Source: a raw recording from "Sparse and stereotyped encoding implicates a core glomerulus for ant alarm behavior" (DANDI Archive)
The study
The authors image the antennal lobe, the brain's first smell centre, in living Ooceraea biroi workers while giving one odour. They ask how alarm pheromones are represented across its glomeruli, and how alike this is between individuals.

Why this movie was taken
It is one of many recordings with alarm pheromones, general odorants or paraffin oil (negative control), and was not chosen for what it shows. Here a worker 91-98 days into adulthood gets 3% 4-methyl-3-heptanol, an alarm pheromone, from 2.3 to 7.3 s. Olfactory sensory neurons express GCaMP6s (brighter when calcium rises); their axons end in the glomeruli. Right lobe; up is lateral, right is anterior, but the picture may be rotated or mirrored. Left panel: fluorescence, dim planes brightened. Right panel: rise over the first two volumes, black 0% or less to white +150%; falls are not shown. Each frame is a maximum projection of 8 of 33 planes (35-140 µm deep, 15 µm apart), so depths overlap. 40 frames, about 1.2 s apart, 0 to 47.18 s; 0.385 µm per pixel. Sideways shifts were corrected plane by plane; bleaching and depth drift were not. Movement can cause speckle, patches or bright edges at right.

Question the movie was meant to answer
Does fluorescence in the antennal lobe change around the odour pulse and, if so, where, when and for how long?

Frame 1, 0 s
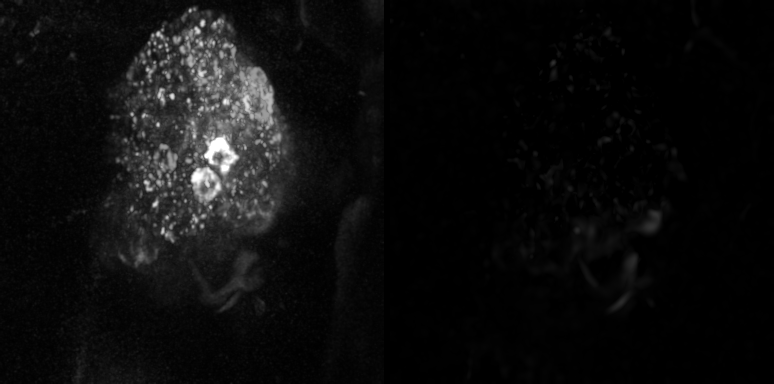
The antennal lobe is at rest, with about two seconds to go before the pheromone arrives. Olfactory sensory neurons in the antenna send axons here, and in insects those sharing a receptor generally converge on the same glomerulus. When an odorant opens the receptor channels, the neurons fire and calcium enters their terminals, driving transmitter release onto projection neurons and local interneurons. GCaMP6s therefore reports the lobe's sensory input, and the experiment asks which glomeruli 4-methyl-3-heptanol recruits, and for how long.

Resting fluorescence already outlines the lobe, but it reflects reporter amount as well as calcium, so bright does not mean active. Two neighbouring structures near its middle stand out, with bright rims and darker cores; they are probably glomeruli whose sensory terminals lie mainly at the periphery, though bright cell bodies are possible. The many puncta may be axonal varicosities, or autofluorescent granules accumulated in this old worker. The branched strands beyond the lobe could be axon bundles or tracheae.

No glomerulus shows a clear calcium rise: the change map is nearly black, as expected for a volume that helps set the baseline. Its faint signal near the strands and adjoining lobe margin is weak and diffuse, more like slight tissue movement than an odour response.

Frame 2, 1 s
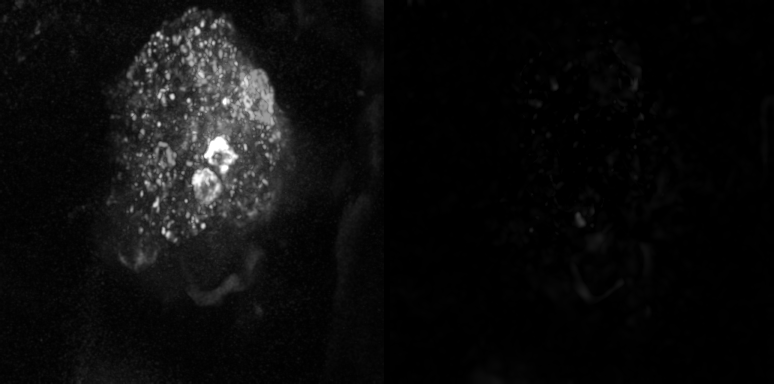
The sensory terminals are still at rest, with roughly a second left before the pheromone. No glomerulus brightens as a unit: the two bright-rimmed structures and the dense cluster at the lobe's edge keep nearly the same form and brightness, so there is no sign of a large spontaneous calcium burst. Because this volume and the last together set the baseline, a small fluctuation between them would be partly averaged away.

What changes is the tissue's position. The strands beyond the lobe go from a branched outline to a single curved one, and the neighbouring lobe margin fades, while the lower bright-rimmed structure shows a slightly fuller core. Calcium would brighten a fixed shape rather than redraw it, so the brain has probably shifted in depth, perhaps pushed by haemolymph pulsation or muscles around the gut. This strengthens the earlier movement reading, and means later signals near that margin need caution.

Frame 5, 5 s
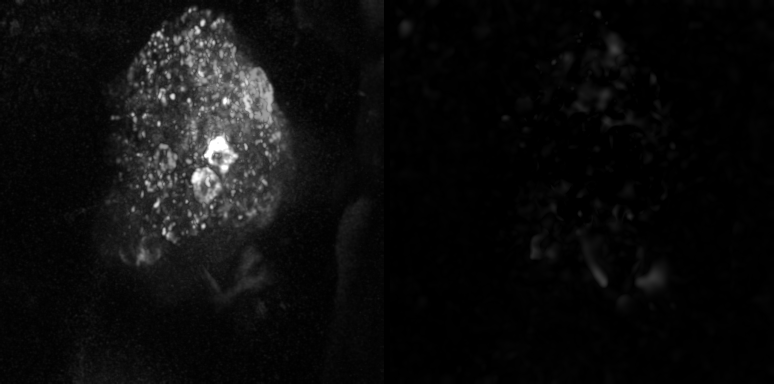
About two and a half seconds into the pheromone pulse, the sensory terminals still show no convincing calcium response. That is not yet surprising: the odour must travel from its vial to the antennae, and in other imaging of this species with the same approach, responses were typically not detected in the first five volumes (PMC11265976). The dense cluster at the lobe's edge holds its form and brightness, while the two bright-rimmed structures have dimmed by about a tenth since the start, more like bleaching or depth drift than an odour effect. Faint patches in the lateral lobe appear around onset, weaken, then return in a different arrangement. They could hide a weak input, but no single glomerulus brightens steadily.

The strands beyond the lobe switch from curved to branched, back to curved, then branched again, and the nearby margin signals come and go with them. This corrects the earlier suggestion of a simple shift: the brain probably moves back and forth, perhaps with haemolymph pumping. Either 4-methyl-3-heptanol has not yet reached or recruited these terminals detectably, or it recruits a small glomerulus between the sampled planes.

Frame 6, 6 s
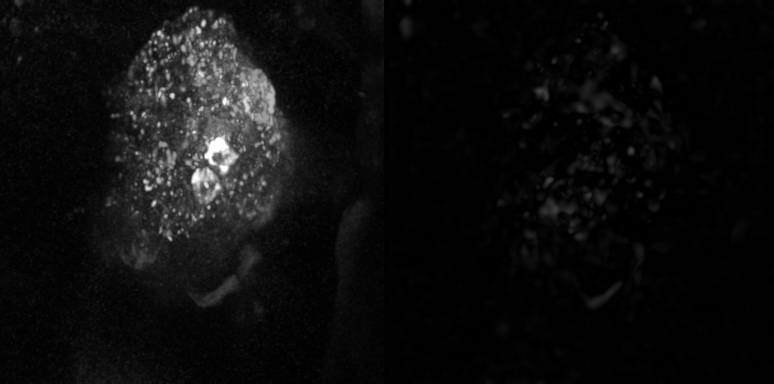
Nearly four seconds into the pulse, the pheromone has still not driven a clear calcium rise in any glomerulus. The two bright-rimmed structures and the dense cluster at the lobe's edge show no convincing whole-unit increase. Instead, weak rises appear as many separate specks across the middle and medial lobe, with a few diffuse patches.

Movement explains this best: the strands beyond the lobe have returned to their curved form, and the margin signals beside them have faded, so the brain has probably moved again. Puncta slipping into or out of the sampled planes would give such scattered gains. Calcium entering the axon terminals of one receptor type should instead brighten a connected glomerular volume and hold there while the odour lasts. The faint medial patch is broader than a single punctum, so weak input there remains possible, but it is new in this volume and would have to persist through the next ones to count.

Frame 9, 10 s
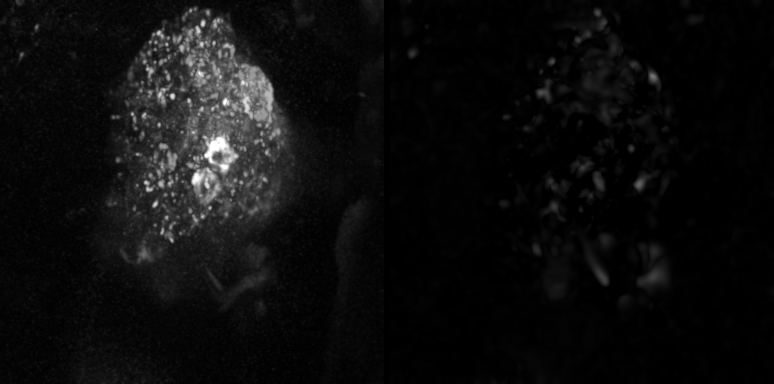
As the pheromone pulse ends at about 7.3 s, the sensory terminals at one small site begin to brighten, the best candidate yet for an odour response. The signal is compact, about 4 µm across, and lies between the lower bright-rimmed structure and the anterior lobe margin. It is weak at offset, then reaches about 50% above baseline at 8.5 s and nearly 60% at 9.7 s, and raw fluorescence there rises while its surroundings do not. It stays in place as the strands beyond the lobe go from curved to branched, as calcium in one set of terminals should. The lag of about six seconds after the nominal odour onset is long for receptor neurons, so it probably includes odour travel; another recording of this ant with the same odour brightens at the same place from the same volume. The site may be a small glomerulus, or the part of one caught by a sampled plane.

Other gains fit movement better. The faint medial patch becomes brighter and more compact around offset, to about 50%, then shrinks, but its outline keeps changing and no matching glomerulus emerges in raw fluorescence. A spot at the outer edge of the dense marginal cluster and signals along the strands strengthen as the branched form returns. The two bright-rimmed structures go on dimming slowly.

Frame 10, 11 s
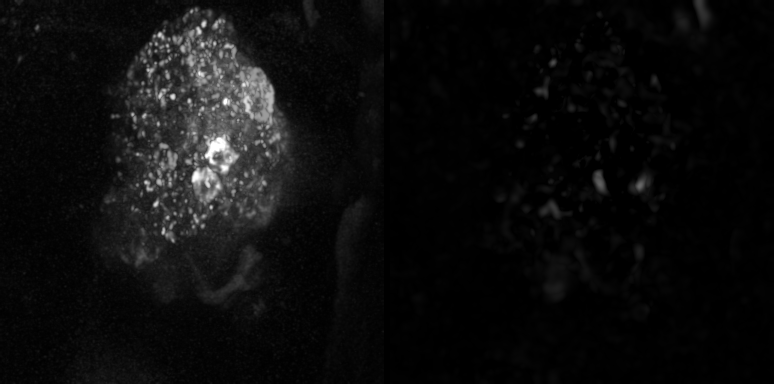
About 3.6 s after the pheromone ends, the anterior site goes on brightening, to about 60% above baseline, while most other gains fade. It keeps its place and outline although the strands beyond the lobe have swung back to their more curved form, so it behaves like calcium in a fixed group of sensory terminals rather than tissue carried into a plane. In other imaging of this species, peak responses are measured at about this stage of a trial (PMC11265976), and alarm pheromones excite only a few of some 500 glomeruli, so a single small site is a plausible response.

Movement explains much of the rest. The diffuse lateral patches weaken and the strong signals along the strands nearly vanish. At the same time, the medial lobe margin becomes fuller in raw fluorescence, and a separate structure well outside the lobe brightens, which shows that the tissue has also shifted. A second compact signal, within the lower bright-rimmed structure, is now nearly as bright as the anterior one. It covers only part of its structure, whose core also looked fuller the last time the strands were strongly curved before the odour. A response there is possible, but drift is as likely.

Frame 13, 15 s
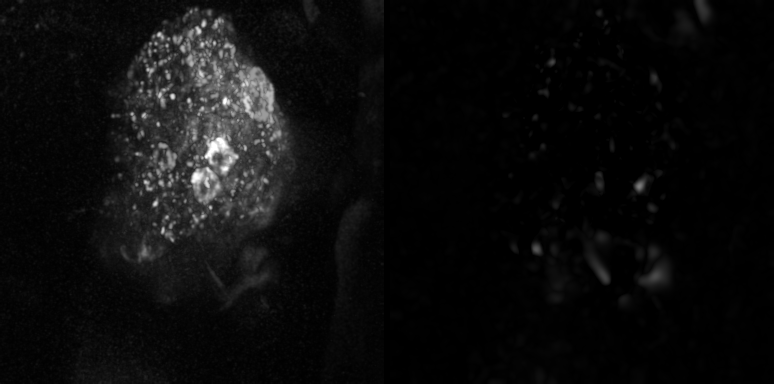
Four to eight seconds after the pheromone ends, the response at the anterior site is on its plateau, about 65 to 75% above baseline. It holds through both positions of the strands beyond the lobe, and raw fluorescence at the site stays well above its level before the odour. Its terminals are therefore probably still loaded with calcium after the valve has closed. Odour lingering at the antennae, continued firing, slow calcium removal and the reporter's own slow decay could all contribute, and the movie cannot separate them.

Around this, the back-and-forth movement goes on. The strands alternate between curved and more branched outlines in successive volumes. Gains along them return with the branched form, while a medial-lobe patch is stronger with the curved form. Such pumping could be faster than it looks, because the lobe is sampled only every 1.2 s. The signal in the lower bright-rimmed structure fades over several seconds, so the two compact signals part. The structure outside the lobe stays raised in both positions: the last interval's shift was not fully undone, and slow drift is probably superimposed on the pumping. A new spot at the medial margin appears only in the latest volume.

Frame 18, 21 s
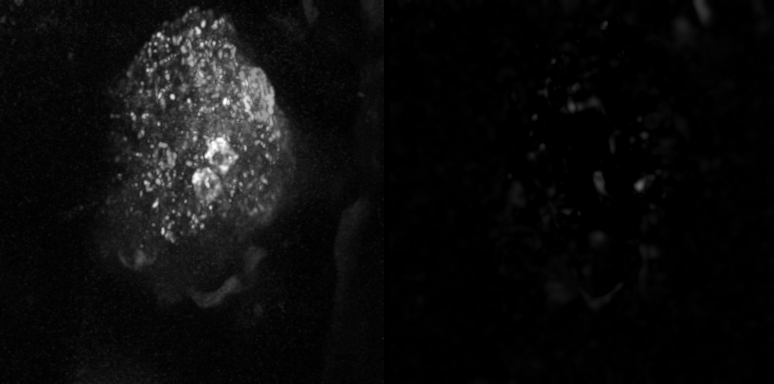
Nine to fourteen seconds after the pheromone ends, the sensory terminals at the anterior site stay excited: the signal dips to about 50% above baseline and then holds near 60%, without moving or spreading. It does so whether the strands beyond the lobe are curved or branched, which keeps a calcium response the best reading. No other glomerulus joins it.

The signal within the lower bright-rimmed structure behaves differently. It strengthens, dips by half, then returns and holds through the last three volumes. This weakens the idea that its earlier fading was calcium being cleared, because cleared calcium should not climb again without new input. Spontaneous firing could supply that input, but the signal stays confined to part of the structure, so a slow depth change at its uneven rim and core is more likely.

The strands curve once, stay branched for three volumes, then curve again. The movement is therefore not strictly alternating, as expected if an irregular or faster rhythm is sampled too slowly. Gains along the strands still follow the branched form, while the new medial-margin spot vanishes after one volume. A weak, patchy band in the lateral lobe recurs in both positions, but its shape keeps changing.

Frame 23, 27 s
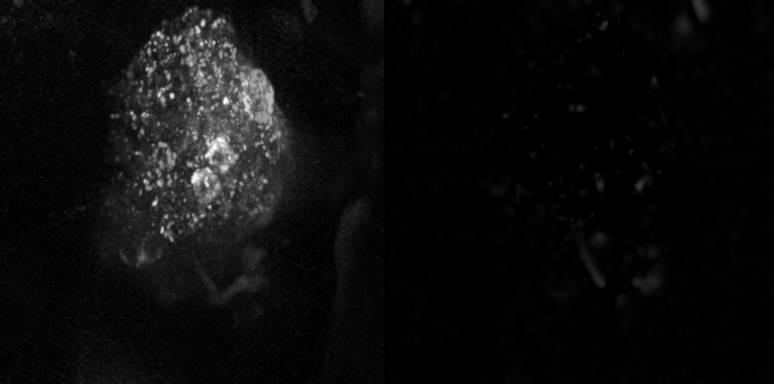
Fourteen to twenty seconds after the pheromone ends, the response at the anterior site begins to fade. Its signal falls from about 60% above baseline to about 35%, still in the same place, as its sensory terminals clear calcium. This slow decline continues across changes in strand position, unlike the gains that movement switches on and off.

The strands beyond the lobe stay curved at first, pass through an intermediate form for two volumes, then become branched again with their straight limb. This gradual passage need not be slow motion: a regular pump sampled about once per cycle, or every few cycles, would be caught at slightly shifting phases.

The signal in the lower bright-rimmed structure weakens, peaks as the straight limb returns, then falls to about a third one volume later with the strands still branched. Its earlier three-volume hold was therefore not a stable plateau, and strand position alone does not explain it. The upper bright-rimmed structure continues to dim slowly, now by about a quarter since the start, regardless of strand position; bleaching or slow drift fits this better than pumping. Lateral specks rise briefly and fade.

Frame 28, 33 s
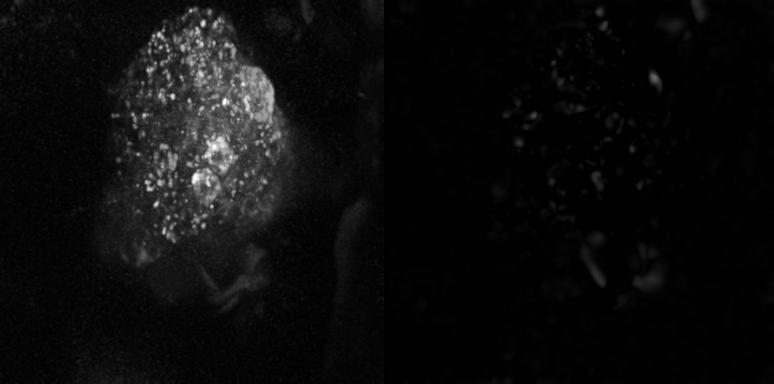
Twenty to twenty-six seconds after the pheromone ends, the response at the anterior site is in its tail, falling from about 30% above baseline to about 20%. Its sensory terminals have taken roughly ten seconds to lose half of the signal and shrink no faster when the tissue moves.

The signal in the lower bright-rimmed structure makes a useful contrast. It peaks at over 40%, almost vanishes one volume later, then returns, nearly vanishes and returns again. So large a loss and recovery within about 1.2 s each way argues against repeated firing seen through slow GCaMP6s, and for tissue slipping in and out of a sampled plane.

The strands beyond the lobe stay branched for most volumes, curve once, then become branched again; a posterior-medial patch peaks with the curved form, repeating the earlier pairing. It lies where the medial patch appeared around odour offset, so that earlier candidate was probably at least partly movement. In the latest volume, scattered specks increase and a spot brightens only at the outer edge of the dense marginal cluster, suggesting boundary displacement rather than input to a whole glomerulus.

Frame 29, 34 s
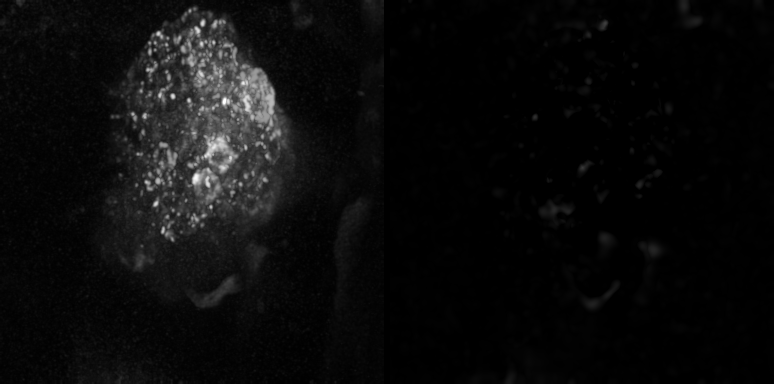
Nearly 27 seconds after the pheromone ends, little is left of the response at the anterior site: about 20% above baseline at its brightest point, broken into a short row of spots. Its sensory terminals have nearly returned to their resting calcium level. Meanwhile the tissue has moved back to its other position. The strands beyond the lobe return from branched to curved, and the posterior-medial patch reappears with them, as it did at earlier curved phases. That repeated pairing points to one region of the lobe being carried into the sampled planes, rather than to terminals firing on their own schedule.

The bright spot at the outer edge of the dense marginal cluster is gone after one volume, as are most of the scattered specks, which supports boundary displacement over calcium entry. The lower bright-rimmed structure largely loses its internal signal while its core looks more divided, and a small new gain lies along its border with the upper structure.

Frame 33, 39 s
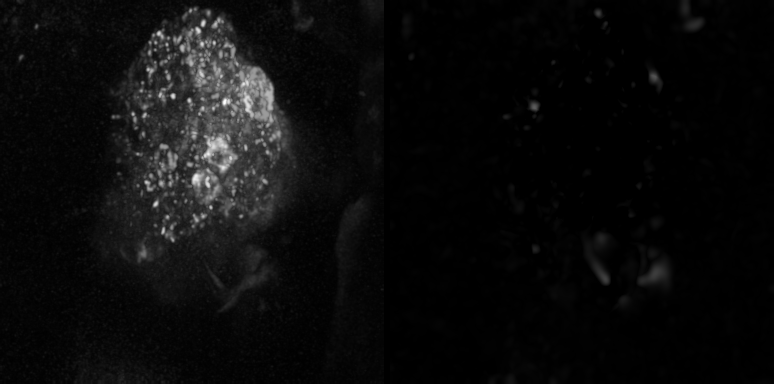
Nearly 32 seconds after the pheromone ends, the response at the anterior site has faded to about its level before the odour, and no other glomerulus has joined. Counted from its appearance near odour offset, calcium in these sensory terminals stayed raised for roughly 25 to 30 seconds.

Several remaining gains follow the tissue's position. The strands beyond the lobe switch from curved to branched, back to curved, then stay branched for two volumes. The spot at the outer edge of the dense marginal cluster appears in each branched volume and vanishes in each curved one, while the posterior-medial patch does the reverse. The edge spot is therefore a repeatable effect of displacement, not the one-volume event it first seemed.

A compact gain near the posterior margin behaves differently: it strengthens while the strands are curved and persists, at varying brightness, once they branch. Late calcium in a few terminals is possible, but it is only punctum-sized, and specks outside the lobe on the same side become visible over the same period. Slow drift added to the pumping probably explains both.

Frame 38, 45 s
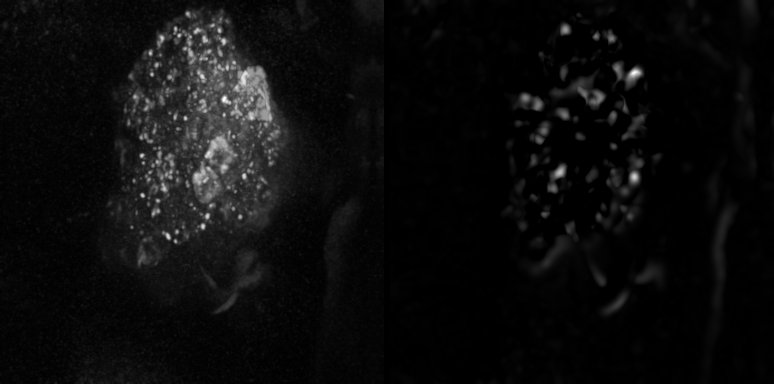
Nearly 38 seconds after the pheromone ends, the brain makes its largest movement so far, and with the anterior response over, no glomerulus shows a calcium rise that can be told from displacement. Gains appear within one volume as scattered specks across the whole lobe, but they also line tissue well beyond it, where no olfactory input is expected. In raw fluorescence the lobe narrows, its puncta rearrange, the dense marginal cluster becomes slimmer and the two bright-rimmed structures dim. Synchronous firing should brighten glomeruli in place; this looks like a change in depth or tilt. Its size and suddenness suggest a body or muscle movement on top of the usual pumping; nothing links it to the odour.

Before that, the strands stay branched, yet the cluster's edge spot vanishes once and returns, so the previous note tied it too neatly to strand position. A weak lateral patch rises and fades over three volumes without a stable outline, while the posterior-margin gain splits in two and weakens.

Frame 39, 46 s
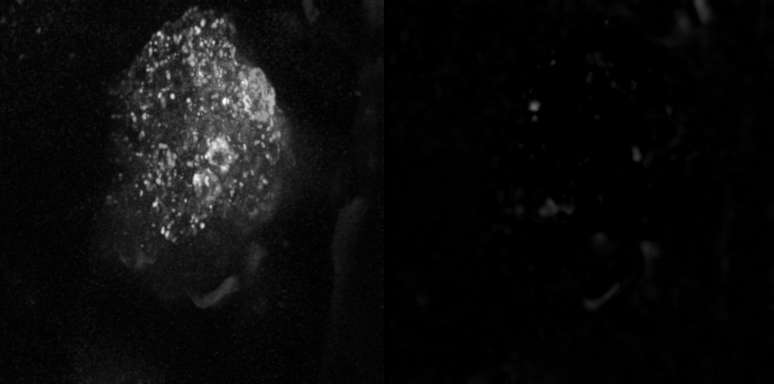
Nearly 39 seconds after the pheromone ends, the brain springs back from its large displacement, and the sensory terminals show no new calcium rise. Almost all the scattered gains vanish within one volume, along with most of those in the tissue outside. The lobe regains its broader outline, the dense marginal cluster fills out, and the upper bright-rimmed structure recovers its rim and dark core. GCaMP6s usually loses calcium too slowly for a lobe-wide burst to disappear so completely in 1.2 s, so this reversal strengthens the movement reading. A brief muscle contraction that then relaxed is a plausible cause.

The strands beyond the lobe are curved again, and the posterior-medial patch returns with them, repeating their usual pairing. The anterior site that responded after the odour is dark once the tissue is back in place, so its brightening in the previous volume came from the displacement and not from renewed input. A few punctum-sized gains remain, but none outlines a glomerulus.

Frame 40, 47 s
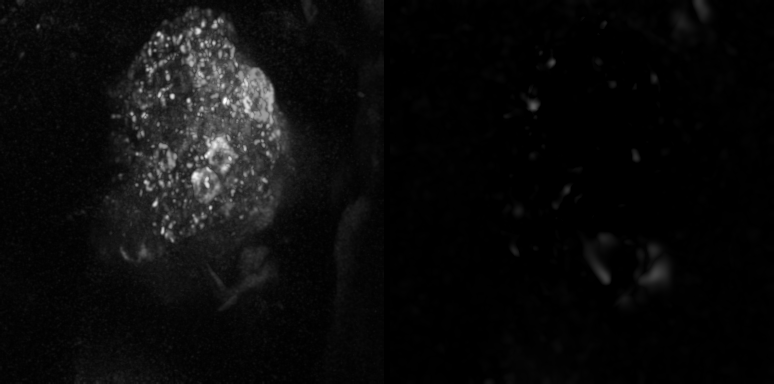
The recording ends nearly 40 seconds after the pheromone, with the anterior response fully faded and the tissue moving to its branched position again. The strands beyond the lobe swap their curve for branches and a straight limb, gains appear along them, and the posterior-medial patch vanishes. A weak spot returns at the outer edge of the dense marginal cluster, in line with its usual though imperfect pairing.

The lower bright-rimmed structure regains a rounder, more complete rim, yet shows no gain over baseline. Both bright-rimmed structures are still about a third dimmer than at the start, so the rounder rim is probably a return in depth rather than calcium entry. The punctum near the posterior margin and a spot anterior to the upper structure survive the switch, so pumping alone does not explain them; slow drift could.

Overall, 4-methyl-3-heptanol probably excited the sensory terminals of one small site, between the lower bright-rimmed structure and the anterior margin, with a late onset and a slow return to rest. Nothing else stands clear of the movement, and weaker or unsampled input remains possible.

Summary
Olfactory sensory neurons carry odour input from the antenna into antennal-lobe glomeruli, where calcium entry at their terminals drives transmitter release. Here 4-methyl-3-heptanol (2.3-7.3 s) probably excited the terminals of one small site, about 4 µm across, between the lower bright-rimmed structure and the anterior lobe margin. Its signal appeared as the pulse ended, reached about 50% above baseline by 8.5 s, stayed near 60-75% from 11 to 15 s and about 60% until 22 s, then faded to its earlier level by 35-39 s. It kept its place whatever the tissue did, and raw fluorescence rose with it.

Movement produced most other gains. Strands beyond the lobe switched irregularly between branched (0, 10, 39, 47 s) and curved (21 s) forms, and a posterior-medial patch and a spot at the edge of the dense marginal cluster followed them, probably because pumping carried tissue into and out of the sampled planes. A larger displacement near 45 s scattered gains across and beyond the lobe, then reversed within one volume. The two bright-rimmed structures dimmed steadily by about a third, while the dense marginal cluster lost only about 3%.

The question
Yes, at one site, late and for long. Nothing rose clearly in the first four seconds of odour (5-6 s); the anterior site rose at 7-8.5 s and stayed raised for roughly 25-30 s. The lag is probably partly odour travel: in other imaging of this species, responses are typically absent in the first five volumes and peak responses are taken from volumes 9-14 (PMC11265976). In a second recording of this ant with the same odour, the same place brightened from the same volume, more strongly. In another ant given 12% 4-methyl-3-hexanol, several compact sites rose at the same stage and faded over tens of seconds. This repeatability is the main argument against drift, though no paraffin-oil control was available. The signal inside the lower bright-rimmed structure rose at 10-11 s but then swung too fast to be read as calcium; the medial patch at offset lies where movement later produced the same patch. Weaker responses, or ones between planes, cannot be excluded, because only 8 of 33 planes are shown, the baseline is two volumes, and falls are hidden.

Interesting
1. One small responding site fits a sparse alarm code: in 60-day-old workers, few of about 500 glomeruli respond, and two "panic glomeruli" respond more than in young ants, one of them not to 4-methyl-3-heptanone (PMC11265976). Whether this site is one of them is unknown. The same ant showed no clear gain there with 4-methyl-3-heptanone, but that baseline was spoiled by movement. Low confidence. Repeats of both odours and paraffin oil, with all 33 planes, would test it.

2. The two bright-rimmed structures dim from the first volume, during and after odour alike. Bleaching or depth drift is likely, but they also start bright and dim in other recordings of this ant, so permanent bleaching alone is doubtful; calcium settling after scanning starts is a guess. A calcium-insensitive red marker and a no-odour recording would separate these.

3. The strands' repeated change of form suggests rhythmic internal pumping, perhaps of haemolymph, sampled too slowly to follow. I am fairly confident of movement, not of its cause. Fast single-plane imaging alongside heartbeat and muscle recording could identify it; the displacement near 45 s could be tested the same way.

